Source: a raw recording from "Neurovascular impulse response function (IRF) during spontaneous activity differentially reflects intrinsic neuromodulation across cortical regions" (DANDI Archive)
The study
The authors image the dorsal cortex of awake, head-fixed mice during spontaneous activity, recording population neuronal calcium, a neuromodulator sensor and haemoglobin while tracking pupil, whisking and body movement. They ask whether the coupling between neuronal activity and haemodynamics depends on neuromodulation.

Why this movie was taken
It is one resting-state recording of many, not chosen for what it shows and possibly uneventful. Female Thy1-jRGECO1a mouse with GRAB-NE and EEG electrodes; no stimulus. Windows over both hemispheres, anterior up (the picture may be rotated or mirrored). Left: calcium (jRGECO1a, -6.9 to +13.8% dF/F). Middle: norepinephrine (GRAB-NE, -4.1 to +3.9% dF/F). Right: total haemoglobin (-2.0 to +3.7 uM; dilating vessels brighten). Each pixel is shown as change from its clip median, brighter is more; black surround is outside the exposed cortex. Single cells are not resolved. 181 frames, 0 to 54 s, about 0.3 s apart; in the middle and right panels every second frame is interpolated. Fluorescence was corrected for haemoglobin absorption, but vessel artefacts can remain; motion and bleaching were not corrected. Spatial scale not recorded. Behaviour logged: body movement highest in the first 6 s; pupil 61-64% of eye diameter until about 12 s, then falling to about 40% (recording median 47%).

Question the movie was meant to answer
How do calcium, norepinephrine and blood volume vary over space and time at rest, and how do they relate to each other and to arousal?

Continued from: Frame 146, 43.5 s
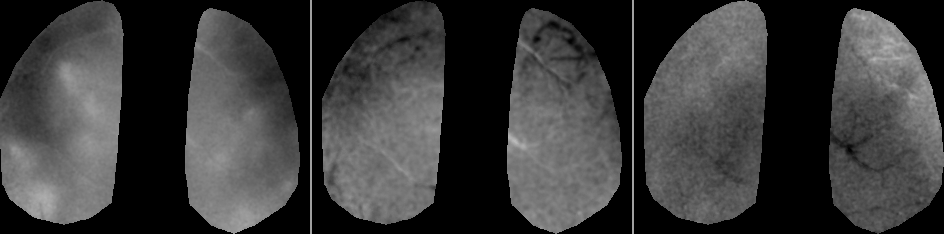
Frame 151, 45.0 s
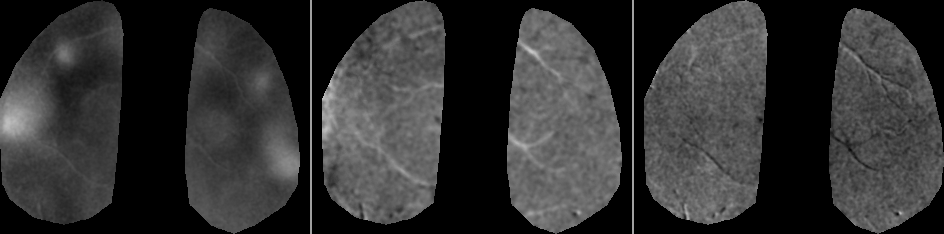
Lateral cortex takes over again as the medial and posterior rebound dies away. Those neurons stay active at 43.8 s, and calcium is almost even by 44.1 s. Small anterior foci pair across the hemispheres at 44.4 s. Activity in one hemisphere then appears just behind its focus at 44.7 s and grows posterolaterally into a strong burst by 45.0 s, while a weaker posterolateral partner fires opposite and medial cortex falls quiet. Recurrent spread or sequential thalamic input could produce this progression, with shared drive pairing the sides.

Blood floods back into medial and posterior cortex. Medial volume is still low at 43.8 s, then rises by about 0.9-1 uM by 44.4 s as the dark tree fades, supporting reopening of constricted arterioles. The medial and posterior firing of 43.5 s, 0.9 s earlier, is a plausible driver; anterior volume, already high, rises only slightly further, so for a moment the whole cortex is blood-rich. Volume then slips at 45.0 s, too soon to be the lateral burst's answer.

GRAB-NE recovers anteriorly as the regional volume difference disappears. Vessels bright in the sensor, faintly so in calcium, but dark in haemoglobin suggest correction error or brain shift, so norepinephrine release remains unproven.

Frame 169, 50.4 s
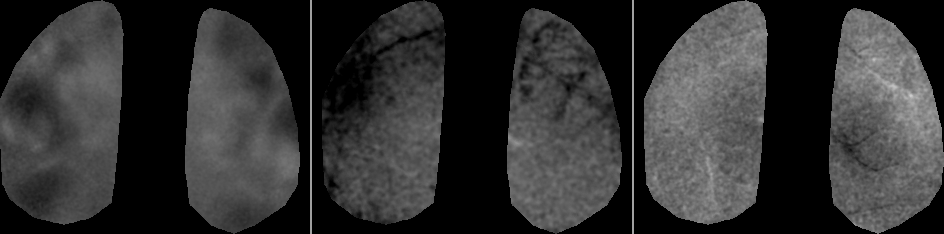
Anterolateral cortex falls into one of its deepest silences, then rebounds, and some vessels now answer individual bursts clearly. The lateral burst peaks at 45.3 s and is gone by 45.6 s, leaving deep silence there as small anterior foci appear on both sides. Lateral-to-central neurons fire in the opposite hemisphere at 45.9-46.2 s, when posterior cortex is also deeply quiet, most of all on the first side. By 46.8 s anterolateral cortex is silent on both sides while medial and posterior cortex is near median, so this resembles a regional down state. One hemisphere rebounds at 47.4-47.7 s, the other fires laterally at 48.3 s, both at 48.6 s, and calcium is weak and patchy by 50.4 s.

Blood volume glows centrally at 47.4-48.0 s, about 1.2-2 s after the nearby burst. It rises along a lateral branch by 49.2 s, within a second of the 48.3-48.6 s bursts there, then across anterior and lateral cortex, while a medial branch stays dark. This focal timing favours local neuronal drive.

GRAB-NE dips anterolaterally at 46.8 s, recovers, then falls to about 2% below median by 50.4 s, deepest in anterior cortex with dark vessels. Norepinephrine may be low with the small pupil, but rising blood volume there again implicates absorption.

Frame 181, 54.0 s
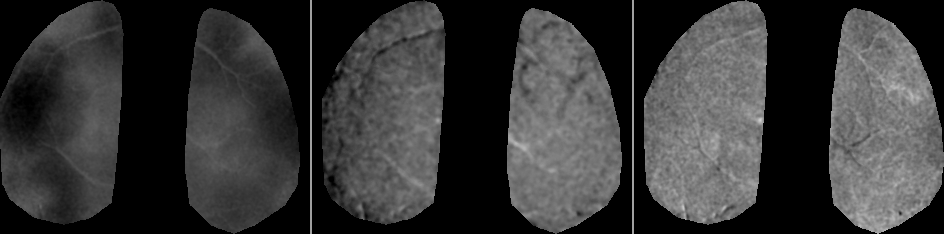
Cortex fires its largest anterolateral burst since movement ended, and activity then passes to posterior cortex and ends in deep lateral silence. A posterolateral burst leads in one hemisphere at 51.0 s; at 51.3 s anterior and central neurons fire in both. Lateral neurons on the opposite side peak at 52.2 s, and by 52.8-53.1 s medial and posterior cortex is active on both sides at about 2-4%. It shrinks to small paired central foci, then lateral cortex falls silent at 54.0 s, continuing the slow, probably quiet-state alternation.

The medial tree darkens most at 52.8 s and has largely reopened by 53.4 s, as blood volume rises by about 0.9 uM in nearly every region, to its highest since the early movement. The medial and posterior firing about 0.6 s earlier is the closest candidate; the 51.3-52.2 s bursts may add to it, and so even a rise could also be systemic.

GRAB-NE falls slightly to about 2% below median at 53.4 s as volume jumps, and rebounds to 1% below at 54.0 s as volume drops back part of the way. Each step still opposes volume, although the sensor ends higher than at 52.8 s with more blood present, so absorption alone may not explain the level. Vessels bright in calcium suggest brain shift or correction error. Local activity explains some dilations; norepinephrine's role remains unresolved.

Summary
While the mouse moved most, neurons across both hemispheres stayed active together from 0.6 s to about 6 s, medially at 9-13%, with ripples on the plateau. Medial arterioles filled by 1.2-1.8 s, and blood volume peaked as a diffuse glow at 3.6-4.2 s. As movement ended, calcium collapsed by 7 s and blood drained toward a medial core. Neurons then fired in brief events: anterolateral bursts, often paired across the midline, alternated with bilateral medial and posterior bursts (23.7, 39.3, 43.5, 52.8 s) and regional silences (42.0, 46.8, 54.0 s), probably a quieter-state rhythm as the pupil shrank. Blood volume pulsed across cortex every 2-3 s, many pulses following a medial or posterior burst. GRAB-NE was highest at 9.6 s and about 2% below median by 51 s, with fast swings that mostly opposed blood volume.

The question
The movie answers partly. Calcium was fast and patchy, blood volume slower and either branching or cortex-wide, and GRAB-NE the most spatially uniform. Calcium tracked body movement closely (r = 0.96 over 2 s averages, mostly from the first 6 s). After 15 s, medial and posterior blood volume followed calcium there by about 0.6-0.9 s (r = 0.55, above shuffled timing), and anterolateral volume followed by about 2 s, more loosely; mid-lateral coupling was not detectable, and the 14.7 s event got no answer. GRAB-NE fell with the pupil over the clip (r = 0.76), but only through their shared slow decline, which uncorrected bleaching could mimic. Its fast swings are not secure norepinephrine: in the control movie with a sensor built not to respond to norepinephrine, the signal fluctuates as much, and in other work a fluorophore with no sensing ability reproduced much of GRAB-NE's apparent response (PMC12119086). Opposition to volume is what constriction would predict, but absorption predicts it too.

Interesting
First, each of six bilateral medial or posterior bursts from 18.9 s on was followed 0.6-0.9 s later by a blood-volume peak, usually cortex-wide. This could be neuronal drive through fast arteriolar dilation, or an arousal or breathing event driving both. Vascular fluctuations shared over large areas are known in awake mouse cortex (PMC4922613). I am fairly sure of the timing, not the cause; blood was sampled only every 0.6 s. Full-rate data with respiration and heartbeat would test it.

Second, anterolateral cortex fell silent while medial and posterior cortex stayed active (39.3, 46.8 s). After 12 s the two sides matched well anterolaterally (r = 0.85) but poorly mid-laterally (r = 0.36), so pairing depends on area. Regional down states with callosal or thalamic coupling could explain this. EEG could identify the state; silencing callosal or thalamic input could test the coupling.

Third, one hemisphere's medial vessels dilated more, though its calcium was no higher (1.8-6.0 s). In another session of this mouse, blood volume also varied more on the side at the same place in the picture. This could mean uneven vascular reserve, or effects of surgery or window quality. Two-photon measurement of vessel diameter on both sides would test it.

